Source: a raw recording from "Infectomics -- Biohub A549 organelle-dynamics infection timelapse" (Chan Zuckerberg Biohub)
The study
Live A549 human lung adenocarcinoma cells carrying fluorescent reporters are imaged in 3D over time on Mantis, a combined label-free and light-sheet microscope. With this marker the archive holds 45 dengue fields (MOI 5, five wells) and 9 uninfected control fields (one well). Fields of one well can overlap, so they are not independent replicates.

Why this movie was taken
It is one field of that collection, not chosen for what it shows; this well received dengue virus at MOI 5. Left panel, fluorescence: green is SEC61B (endoplasmic reticulum), magenta is pAL40, a viral infection reporter. From general knowledge, not the record, such flavivirus sensors are anchored in the endoplasmic reticulum and move into the nucleus once cut by the viral protease. Right panel: label-free phase of the same field, one plane. 67 frames, 30 min apart, 3 to 36 h after infection (taking the archive's 'hours post perturbation' as the first frame); 0.227 µm per pixel. Fluorescence is a projection that may not span the cells' whole depth, shown with gamma 0.7 and fixed contrast; the brightest parts can saturate. Bleaching, drift and focus are uncorrected.

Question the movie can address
Do the distribution and brightness of the two markers, and the appearance of the cells, change over this period, and if so when and in which cells?

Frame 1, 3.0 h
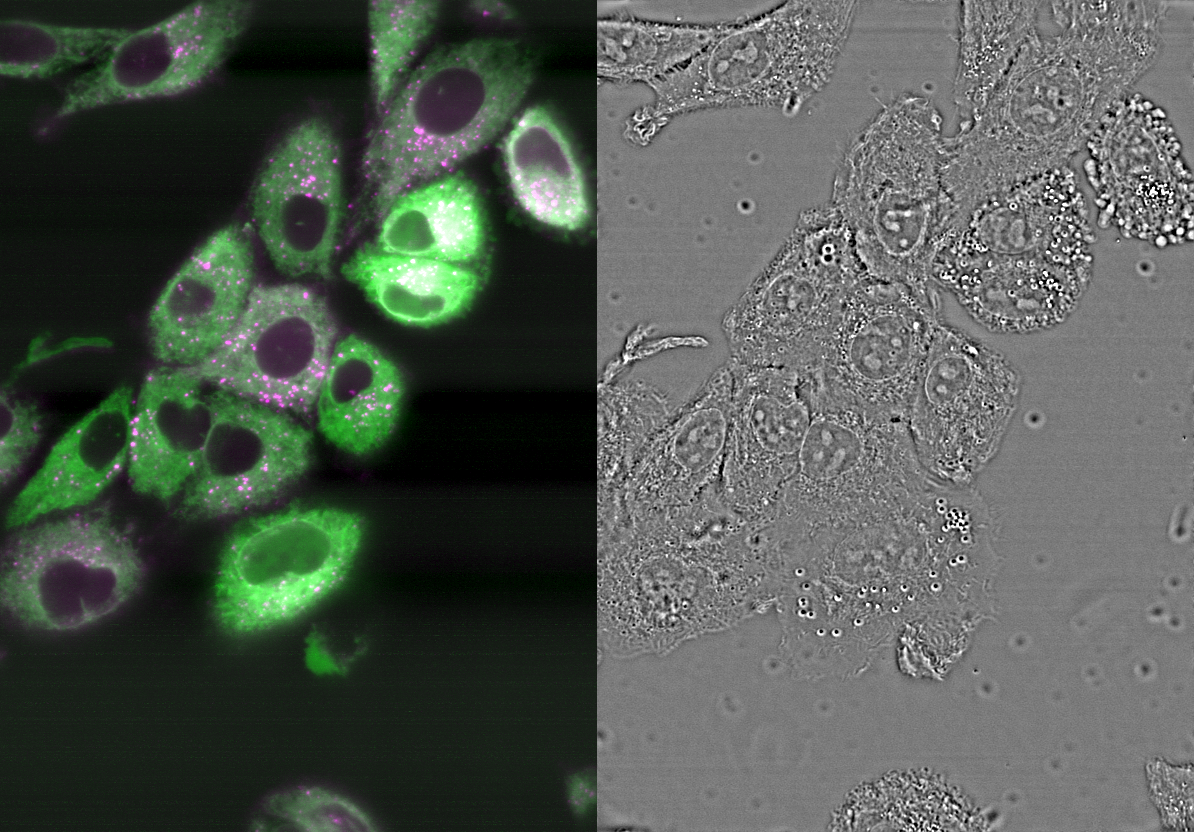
These A549 lung carcinoma cells are meeting dengue virus, which does its work on the endoplasmic reticulum (ER). SEC61B, a subunit of the channel that feeds new proteins into the ER, marks that membrane. From other work, dengue enters by endocytosis, its RNA is translated at the ER into one polyprotein, and the viral protease NS2B-3 cuts this on the cytosolic face, before replication remodels ER membranes. pAL40 should expose that step: intact sensor stays on the ER, and cleaved sensor moves into the nucleus.

At 3 h no cell shows clear nuclear accumulation of pAL40. Nuclei are darker than the cytoplasm, where the sensor forms a diffuse haze plus bright puncta, probably sensor held in lysosomes or aggregates. This fits too little protease so early, though it cannot show which cells have taken up virus. SEC61B fills the cytoplasm and outlines several nuclei, with expression varying widely between cells, so each cell must be compared with itself.

Most cells are flat, attached and have distinct nucleoli in phase. A few, including a rounded, strongly SEC61B-positive pair, are packed with refractile droplets or vacuoles; stress or lipid storage that predates infection is more likely than a viral effect this soon.

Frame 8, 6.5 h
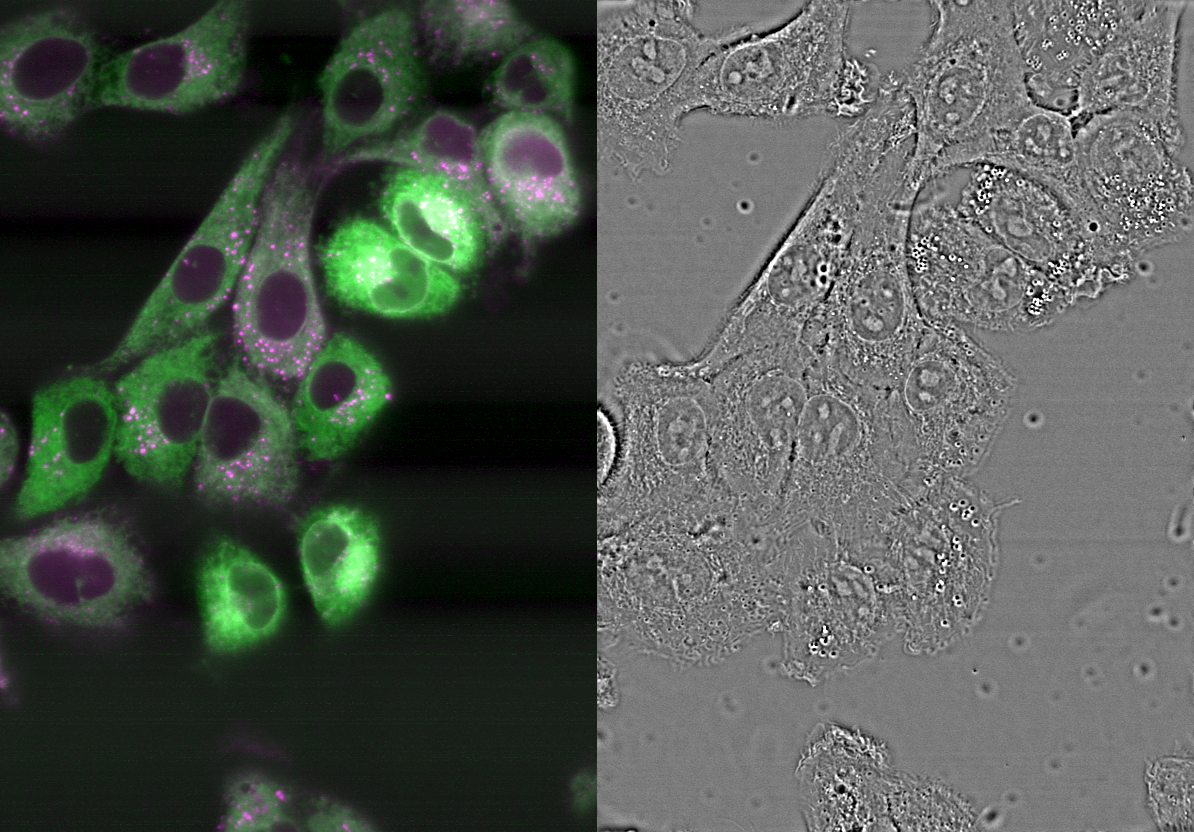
The cells are still cycling and moving normally, with no clear sign of viral protease activity. The large, strongly SEC61B-positive cell at the lower edge of the group stays flat through 5.0 h. At 5.5 h it is in mitosis: it is rounded on retraction fibres, with ER excluded from the central chromosome region. By 6.0 h it has become two daughters, which respread by 6.5 h with SEC61B-lined nuclei and a share of the droplets each. A second cell near the top rounds and divides over the same period. If either took up virus, it has not blocked mitosis by this time.

pAL40 remains cytoplasmic and punctate. The faint nuclear haze, most noticeable in the droplet-rich cell at upper right, was there at 3 h and could be out-of-focus signal.

The droplet-filled pair has flattened and kept its droplets, which argues against progressive injury; they may be recently divided sisters. Two neighbours stretch into long, thin shapes, consistent with migration.

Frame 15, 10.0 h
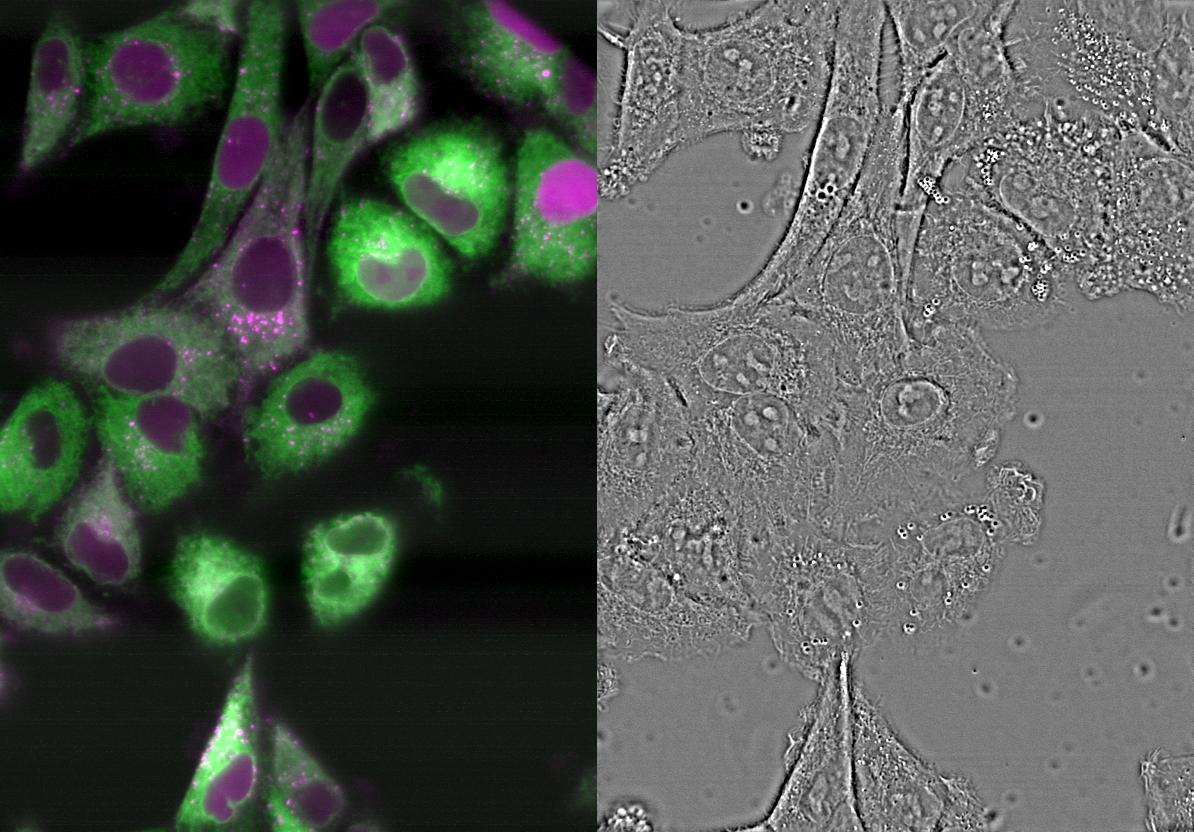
Viral protease now appears active in at least two cells. The droplet-rich cell at upper right holds a low, flat nuclear pAL40 signal through 5.5 h, so that early haze was background. The signal then climbs from about 6.5 h, overtakes the cytoplasm by 8.0 h and by 10.0 h is about three times its 5.5 h level. Over the same hours its diffuse cytoplasmic pAL40 falls to well under half while SEC61B falls much less, so sensor has probably been cut from the ER and imported, rather than simply made in greater amount. This timing matches the roughly 8 h onset reported for a similar dengue sensor in another cell line [PMC9640912].

A cell at the field's upper edge follows, about doubling its nuclear signal between 7.5 and 10.0 h, and the long migrating cell gains more weakly. The puncta-rich cell beside the long one keeps a dim nucleus, so response is asynchronous, perhaps reflecting virus dose or entry time.

Proliferation continues: a cell at lower left is rounded around dark chromosomes at 8.5 h and is two daughters by 9.0 h. One daughter of the earlier mitosis has a lobed, SEC61B-lined nucleus, possibly from imperfect chromosome segregation. The ER shows no obvious collapse.

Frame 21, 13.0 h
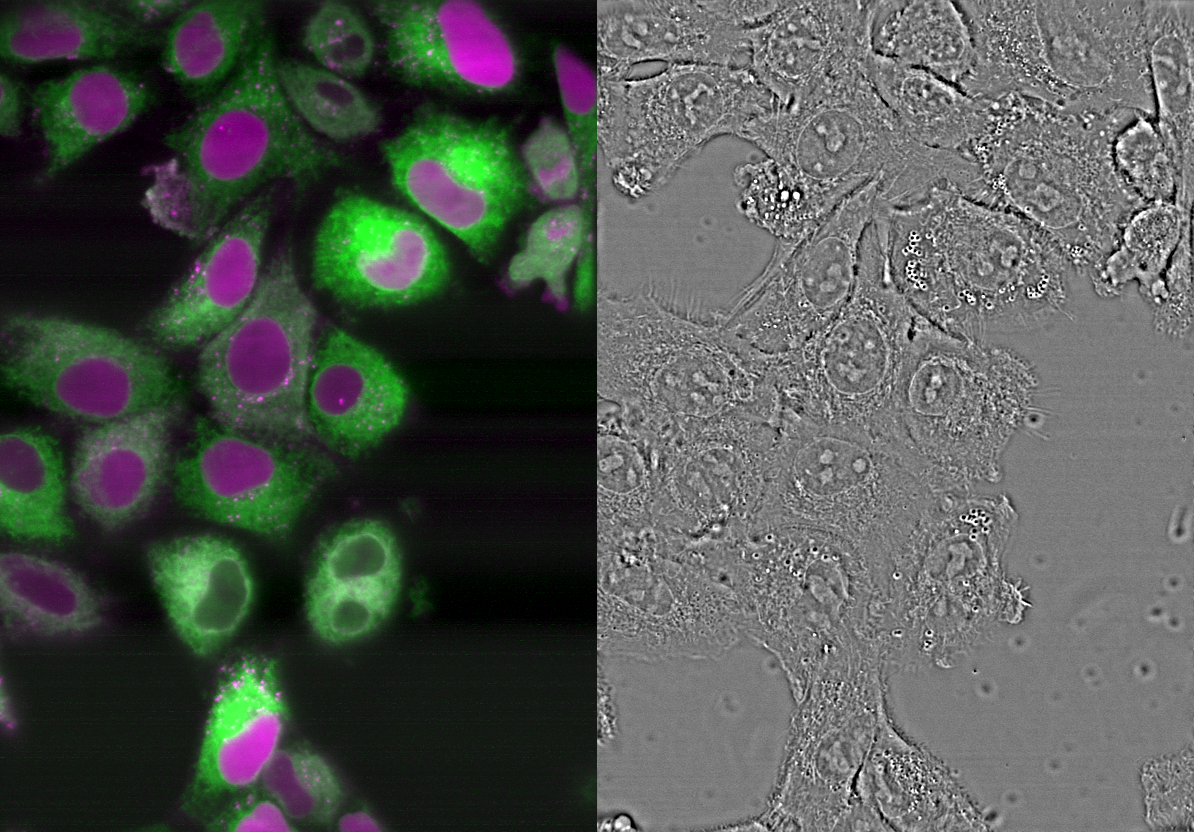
PAL40 is now moving into the nuclei of most cells. The puncta-rich cell that lagged at 10 h gains gradually, while its puncta thin out and its cytoplasmic haze drops. The long migrating cell keeps gaining as it shortens and spreads, and a lower-edge cell reaches strong filling. This fits viral protease accumulating in cell after cell, as expected at MOI 5. Sensor-filled nuclei cover about 19% of the cell area here, against 2-6% counted the same way in three uninfected fields at this hour, where nuclei stay dark, so infection-independent sensor turnover cannot explain the rise. The two droplet-bearing sisters of the early mitosis keep dark nuclei despite apparent cytoplasmic sensor, so the response is not yet universal.

Nuclear sensor does not preclude division. A pAL40-positive cell rounds at 11.5 h, and its daughters have refilled nuclei by 12 h. A strongly positive cell beside the SEC61B-bright pair disperses its sensor at 12.5 h, then splits, consistent with nuclear envelope breakdown releasing soluble, import-competent sensor. Another cell divides near the top. SEC61B shows no clear collapse.

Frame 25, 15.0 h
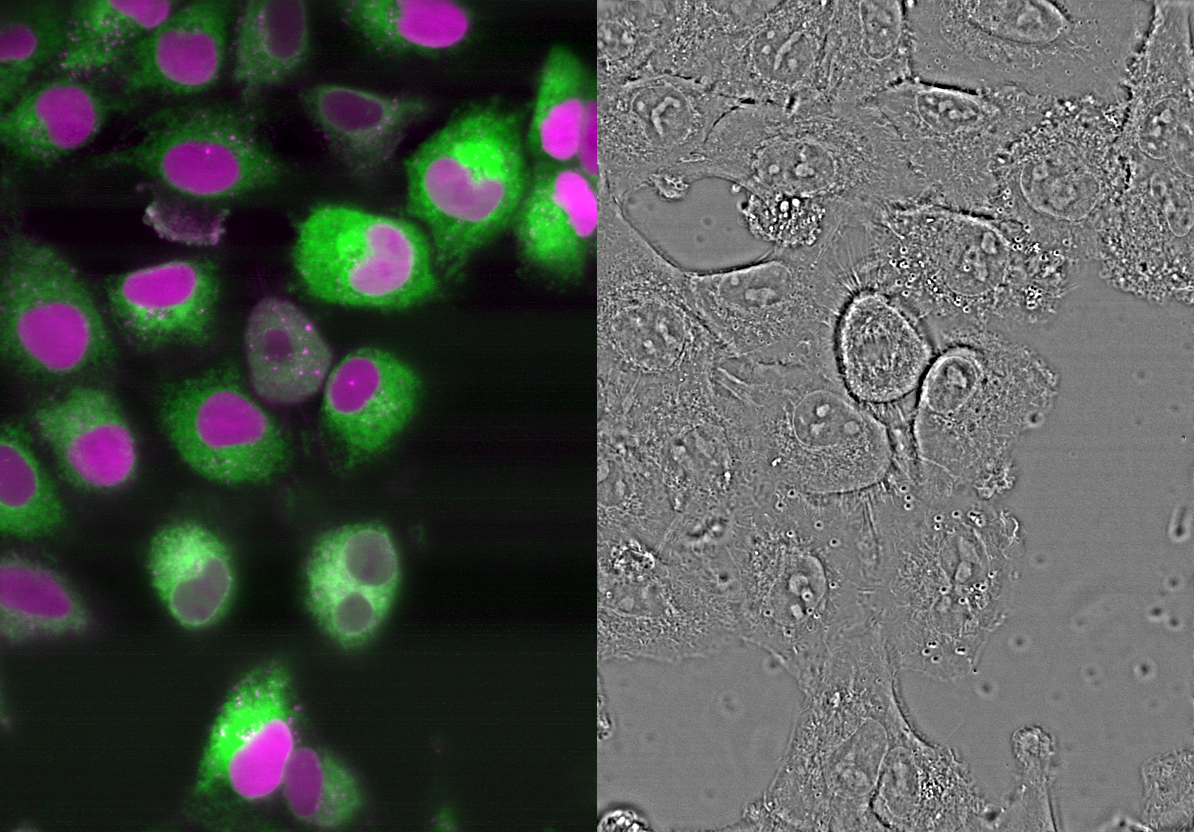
Nuclear pAL40 keeps rising in most cells, consistent with continuing viral protease activity. The formerly long cell shows this strongly as it spreads, as do its neighbours further left, while their cytoplasm keeps clear SEC61B. The droplet-bearing sisters, which I called non-responders at 13 h, now gain too, their nuclear signal about doubling in two hours. They are therefore lagging rather than uninfected, because nuclei in the uninfected fields do not fill over this time.

Cells with imported sensor still enter mitosis. The puncta-bearing cell at the centre of the group keeps a filled nucleus through 14.5 h as its edges draw in. By 15.0 h it is rounded, with pAL40 spread through the cytoplasm and a dark central zone, probably chromosomes excluding both markers. Its nuclear loss therefore probably reflects envelope breakdown, not lost protease activity. The pair that split at the right edge reverses this step, refilling its nuclei by 13.5 h and then respreading.

In the SEC61B-bright pair, dense ER sits against indented nuclei. Virus-remodelled membrane is possible, but high expression and cell thickness could explain it.

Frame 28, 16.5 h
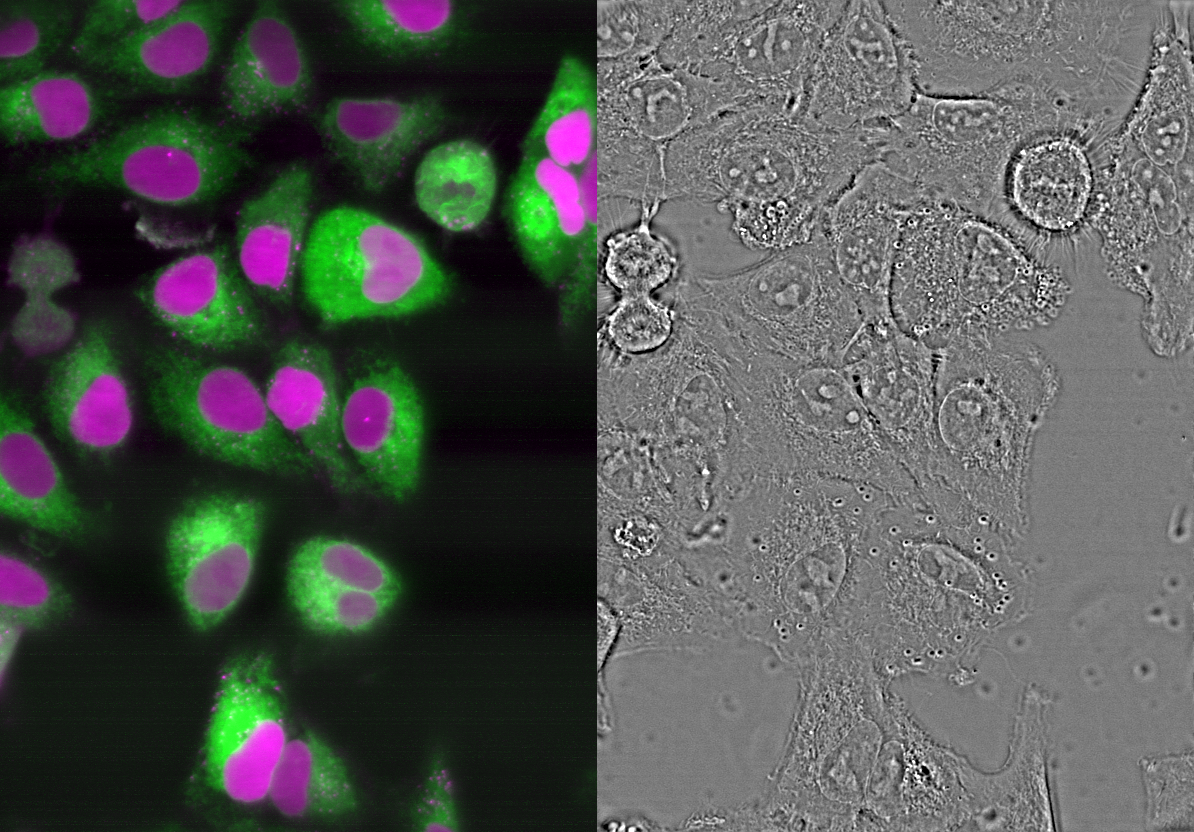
Mitosis releases and then restores the nuclear pool of pAL40 in cell after cell, so the sensor reaching the nucleus is already cleaved and import-competent. The central cell rounded at 15.0 h is two daughters by 15.5 h with sensor concentrated in their nuclei, which fill further as the daughters spread. So quick a return favours re-import of existing cut sensor over a fresh round of cleavage. Uninfected cells make the contrast: after division they rebuild nuclei that exclude pAL40. A broad cell at left has a filled nucleus at 15.5 h. At 16.0 h it has drawn in and dispersed its sensor around dark, probably chromosomal zones, and by 16.5 h it is a dumbbell in cytokinesis.

One of the SEC61B-bright pair rounds by 16.5 h, with a marker-free central bar consistent with aligned chromosomes. Its dense ER beside an indented nucleus did not prevent mitotic entry, which weakens my suggestion of virus-remodelled membrane.

The droplet-bearing sisters gain more nuclear pAL40, including both lobes of the lobed nucleus. The nucleus of the non-lobed sister is about three times as bright at 16.0 h as at 13.0 h, so this is delayed cleavage rather than no response.

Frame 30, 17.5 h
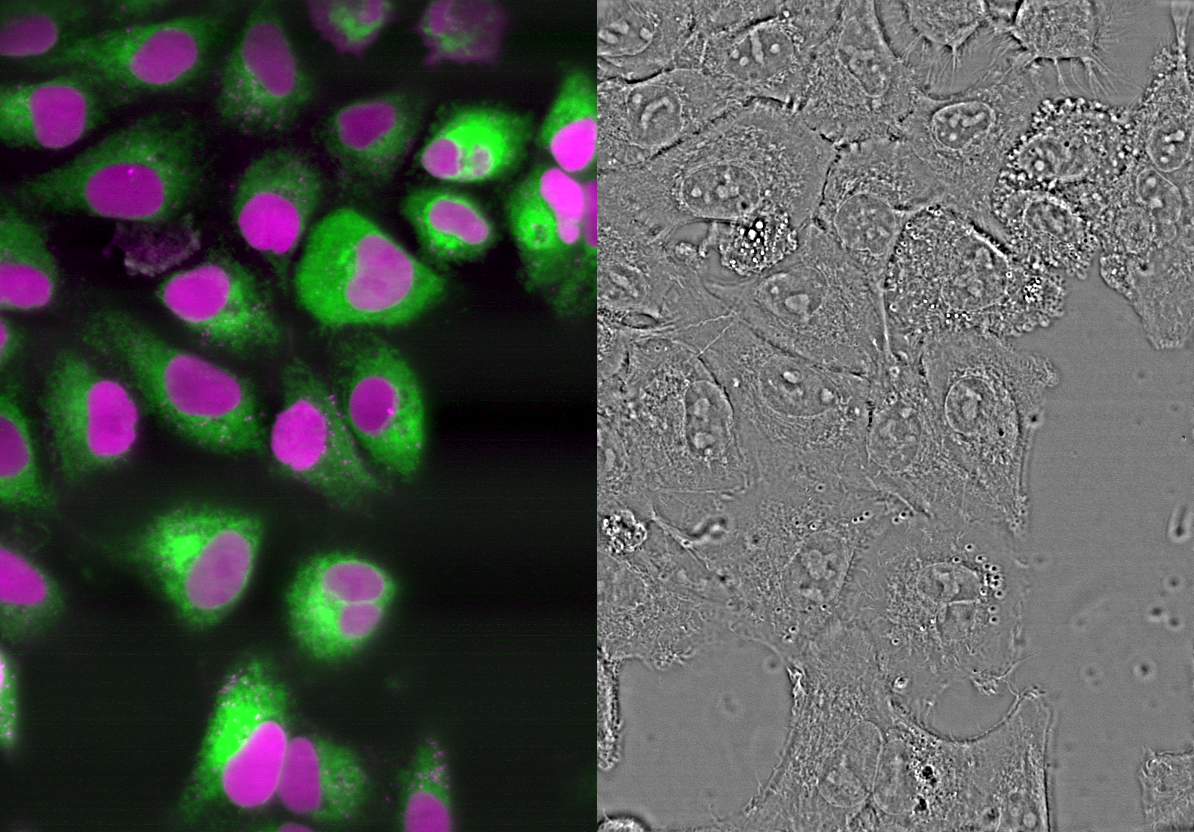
The nuclear pool of pAL40 re-forms after each mitosis, and the latest division shows this depends on a rebuilt nuclear envelope. The SEC61B-bright cell that was in mitosis at 16.5 h is two daughters by 17.0 h. The lower already concentrates sensor in a narrow, compact nucleus, while the upper still holds it diffusely. By 17.5 h the upper has caught up, but its sensor fills one main compartment and one or more smaller bodies ringed by SEC61B. These are probably micronuclei or lobes left by imperfect chromosome segregation, able to import sensor; overlapping folds of one nucleus are also possible. A virus-caused defect cannot be inferred from one cell.

The left-hand cell in cytokinesis has two sensor-filled nuclei by 17.0 h. At the top edge, another filled cell rounds and disperses its sensor at 17.0 h, then splits by 17.5 h, its daughters still on retraction fibres with no clear refilled nucleus.

Non-dividing neighbours keep filled nuclei and spread SEC61B, with no visible sign of death.

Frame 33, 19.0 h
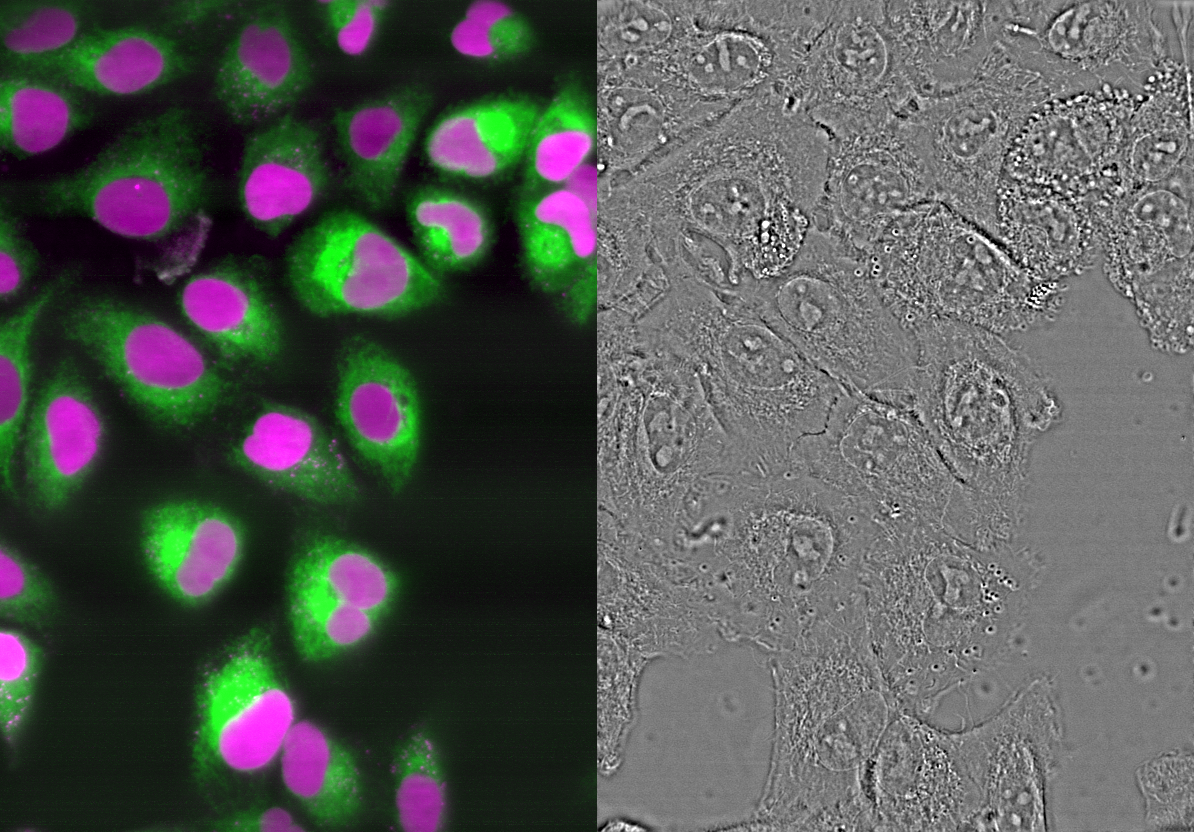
The ER is now gathering beside the nucleus in several pAL40-positive cells. The large SEC61B-bright cell that did not divide has evenly spread ER through 18.0 h. By 18.5 h a dense SEC61B mass sits in the hollow of its nucleus while its outer cytoplasm dims, and this persists at 19.0 h. The non-lobed droplet-bearing sister compacts its ER more gradually. Across this field compact SEC61B patches rise from 9 at 13 h to 25 at 19 h, whereas in three uninfected fields they hardly change. Other work describes dengue building replication membranes from perinuclear ER, and perinuclear ER signal rising with nuclear sensor in infected but not uninfected cells [PMC9640912], so this revives the remodelling idea I weakened at 16.5 h. It is not specific cell by cell: strong SEC61B expressors in the uninfected fields can also pack ER beside indented nuclei, and many neighbours here with equally filled nuclei keep spread ER.

The top-edge daughters refill their nuclei by 18.0 h and then respread. My micronucleus reading at 17.5 h now looks unlikely: that daughter shows one main nucleus by 18.0 h, favouring folds of a re-forming nucleus. Its sister's nucleus curves around ER. Interphase cells hold their nuclear sensor, with no clear death.

